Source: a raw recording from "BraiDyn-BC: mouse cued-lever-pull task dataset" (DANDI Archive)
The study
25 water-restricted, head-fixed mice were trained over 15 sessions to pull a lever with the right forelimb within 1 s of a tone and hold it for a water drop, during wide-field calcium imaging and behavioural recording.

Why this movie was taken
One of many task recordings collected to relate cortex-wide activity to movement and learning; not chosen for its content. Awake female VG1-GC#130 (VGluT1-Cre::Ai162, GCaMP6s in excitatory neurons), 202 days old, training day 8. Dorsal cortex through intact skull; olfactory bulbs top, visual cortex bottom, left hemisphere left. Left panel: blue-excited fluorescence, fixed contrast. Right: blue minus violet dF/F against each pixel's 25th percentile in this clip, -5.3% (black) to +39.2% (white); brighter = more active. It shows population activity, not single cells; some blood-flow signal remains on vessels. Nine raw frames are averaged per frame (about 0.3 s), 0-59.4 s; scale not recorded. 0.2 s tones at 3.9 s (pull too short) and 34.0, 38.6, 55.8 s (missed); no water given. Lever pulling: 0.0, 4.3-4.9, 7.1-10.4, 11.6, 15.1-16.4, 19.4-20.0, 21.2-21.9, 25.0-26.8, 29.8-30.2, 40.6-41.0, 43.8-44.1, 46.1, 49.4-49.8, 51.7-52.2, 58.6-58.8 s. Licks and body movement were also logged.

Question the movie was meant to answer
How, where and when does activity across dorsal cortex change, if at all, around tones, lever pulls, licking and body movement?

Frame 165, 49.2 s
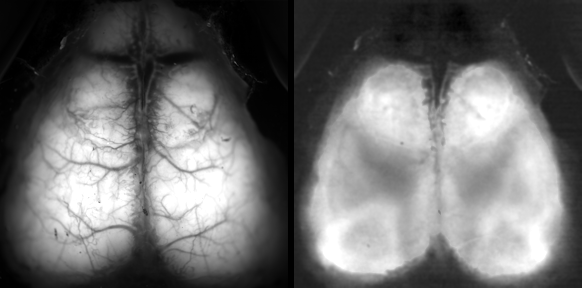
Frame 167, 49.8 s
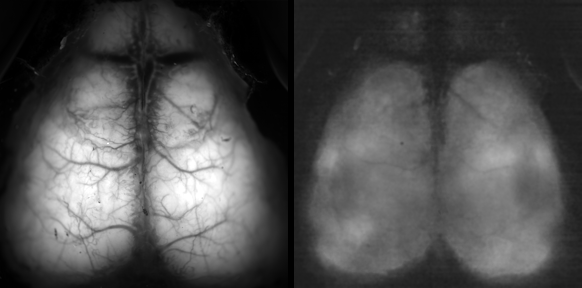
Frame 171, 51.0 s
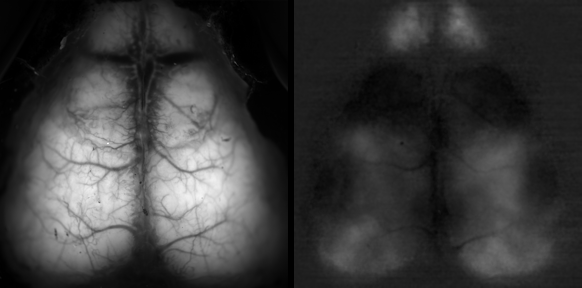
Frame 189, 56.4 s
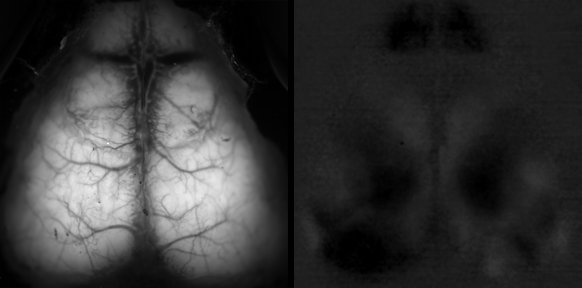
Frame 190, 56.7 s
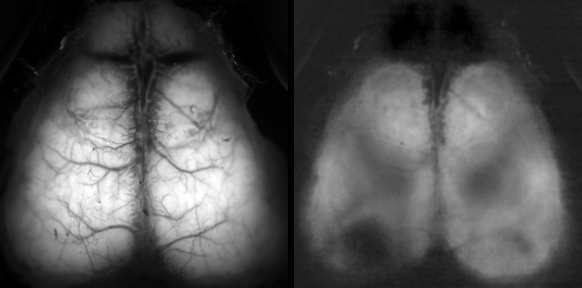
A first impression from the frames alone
Abrupt cortex-wide synchronous surges, one without any logged movement. Excitatory populations across almost the whole dorsal cortex fire together within one 0.3 s step at 49.2 s and again at 56.7 s. The second surge has no pull or lick and below-average load. The olfactory bulbs stay low in both, which argues against a lighting change, and the 49.2 s brightening is visible in the raw fluorescence too. Known: some GCaMP6 lines show brief interictal-like events, but this line was not among those tested in the work cited in the notes. Inference: interictal-like synchrony, an arousal burst, or a whisker or face movement the sensors missed. Another session of this mouse reportedly has similar surges, so it may be a trait of the animal. The 56.7 s surge comes 0.9 s after a missed tone, so a delayed arousal response is not excluded.

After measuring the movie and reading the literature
Cortex-wide activity flashes recur in one mouse
In one mouse, almost the whole upper surface of the brain brightened for roughly half a second to a second, six times in three one-minute clips and in five of those without a pull or lick in the same instant, which resembles epilepsy-like flashes known from some calcium-sensor mice but has not been tested electrically.

The decisive tests, ECoG and 30 Hz traces with face video, could not be run here, so the cause is untested.

The surges themselves are real. At 49.2 s mean cortical signal jumps from 1.7 to 29.1% in one 0.3 s frame, with every cortical pixel rising by more than 8%; at 56.7 s it jumps from -0.9 to 15.3%, with 96% of pixels rising. Raw blue light shows the same rise, the implied violet signal is flat, the bulbs hardly change and the image does not move. Averaging and subtraction cannot create such a rise, but they hide its onset order and true width.

The behaviour cuts both ways. The 56.7 s surge has no pull or lick. Yet three of the four large steps in this clip share a frame with a pull onset, which chance would give with probability 0.0013. Ordinary pulls give much smaller steps, median 4.9. A missed tone is unlikely: nine other missed tones were not followed by a surge.

The stronger case is day 13 of the same mouse. Five brief peaks between 30.3 and 38.7 s come with no pull or lick logged and low load. Altogether, brief whole-cortex peaks over 15% number six in three clips of this mouse and none in three clips of three other mice. Five of those six have no pull or lick in their frame.

Several results speak against a simple epileptiform reading. The rate of these peaks, 0.03-0.07 per second on days 8 and 13 and zero on day 9, lies below the published 0.1-0.5. The maps vary between an anterior and a frontal plus posterolateral pattern, unlike the stereotyped published events. When each clip is scaled to its own range, mouse 54 also shows some brief peaks. Low bulb signal precedes surges, but it precedes ordinary steps in two of three other mice as well, which favours a normal exit from quiet rest.

The nearest opened paper, Steinmetz 2017, describes brief, bilateral, >10% interictal-like flashes confirmed by LFP, but not in Ai162. The dataset paper states that its animals showed no such activity, citing Fig. S2, which I could not see. What would be new is one candidate exception in one animal; nothing here extends to the line.

I put interictal-like bursts at about 50%, a physiological state transition at 27% and movement at 18%. Users of this dataset should check mouse 130 before pooling it.

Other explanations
1) Physiological exit from quiet rest (arousal burst or up-state-like wave), about 27%. For: all 8 large events on days 8 and 13 start with bulb signal low (rank 0.04-0.30); bulb level predicts the next cortical step in 5 of 6 clips (rho -0.18 to -0.47), including 2 of 3 other mice; mouse 54 has scaled peaks. Against: absolute size, and return to baseline within about 0.6-0.9 s for 56.7 s and the day-13 events.
2) Pull preparation or unlogged whisk, face or body twitch, about 18%. For: 3 of 4 main-clip events on pull onset; load known only as 2 s means. Against: 5 day-13 peaks and 56.7 s have no pull or lick; ordinary pulls give median steps of 3.8-4.9 in this mouse. A burst could itself cause a twitch; untested.
3) Delayed response to the 55.8 s missed tone, about 2%, for 56.7 s only. Steps stay <=1.0 for three frames after the tone; the other missed tones, 2 in this clip and 7 on day 13, have no such step within 1.8 s.
4) Lamp, motion or blood-flow artefact, about 3%: implied violet flat, bulbs stable, shift <=0.05 px. Violet was reconstructed from the panels, not viewed directly.

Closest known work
Nearest opened: PMC5604087 (Steinmetz 2017). Same: brief, >10% dF/F, large bilateral cortical events, judged by a prominence-width plot. Differs: Ai162 is not among its lines; nearest listed are Slc17a7-Cre;Camk2a-tTA;Ai93 1/5 mice and Slc17a7-Cre;Ai95 0/7; its events are more frequent, stereotyped within a recording, antero-lateral and usually weak in visual cortex, and were confirmed by LFP. Left as new: one candidate animal of VGluT1-Cre::Ai162, with some events strong posteriorly.
PMC12307678 (source; opened): same line and data; states no such events.
PMC6086366 (Daigle 2018, Ai162 source; tried, not available): whether it tested this cross is unchecked.
PMC13326863 (not opened; abstract): whisking bouts with subtle body twitches, relevant to rival 2.
PMC6331430 (not opened; abstract): large slow fluctuations in quiet wakefulness, relevant to rival 1.

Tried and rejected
- Lamp, motion, blood flow, duplicated frames: rejected.
- Tone-evoked response: rejected.
- One stereotyped map: not supported, also after registering the days.
- Low bulb signal as a specific marker: rejected, seen in other mice.
- Decay constants at 0.3 s sampling: unreliable.
- Clean separation of mouse 130 after scaling to each clip: failed for mouse 54.
- Rate match to published events: failed except frontal, day 13.
- Ten literature searches showed no paper reporting such events in Slc17a7-Cre;Ai162; weak evidence, as the collection is partial.

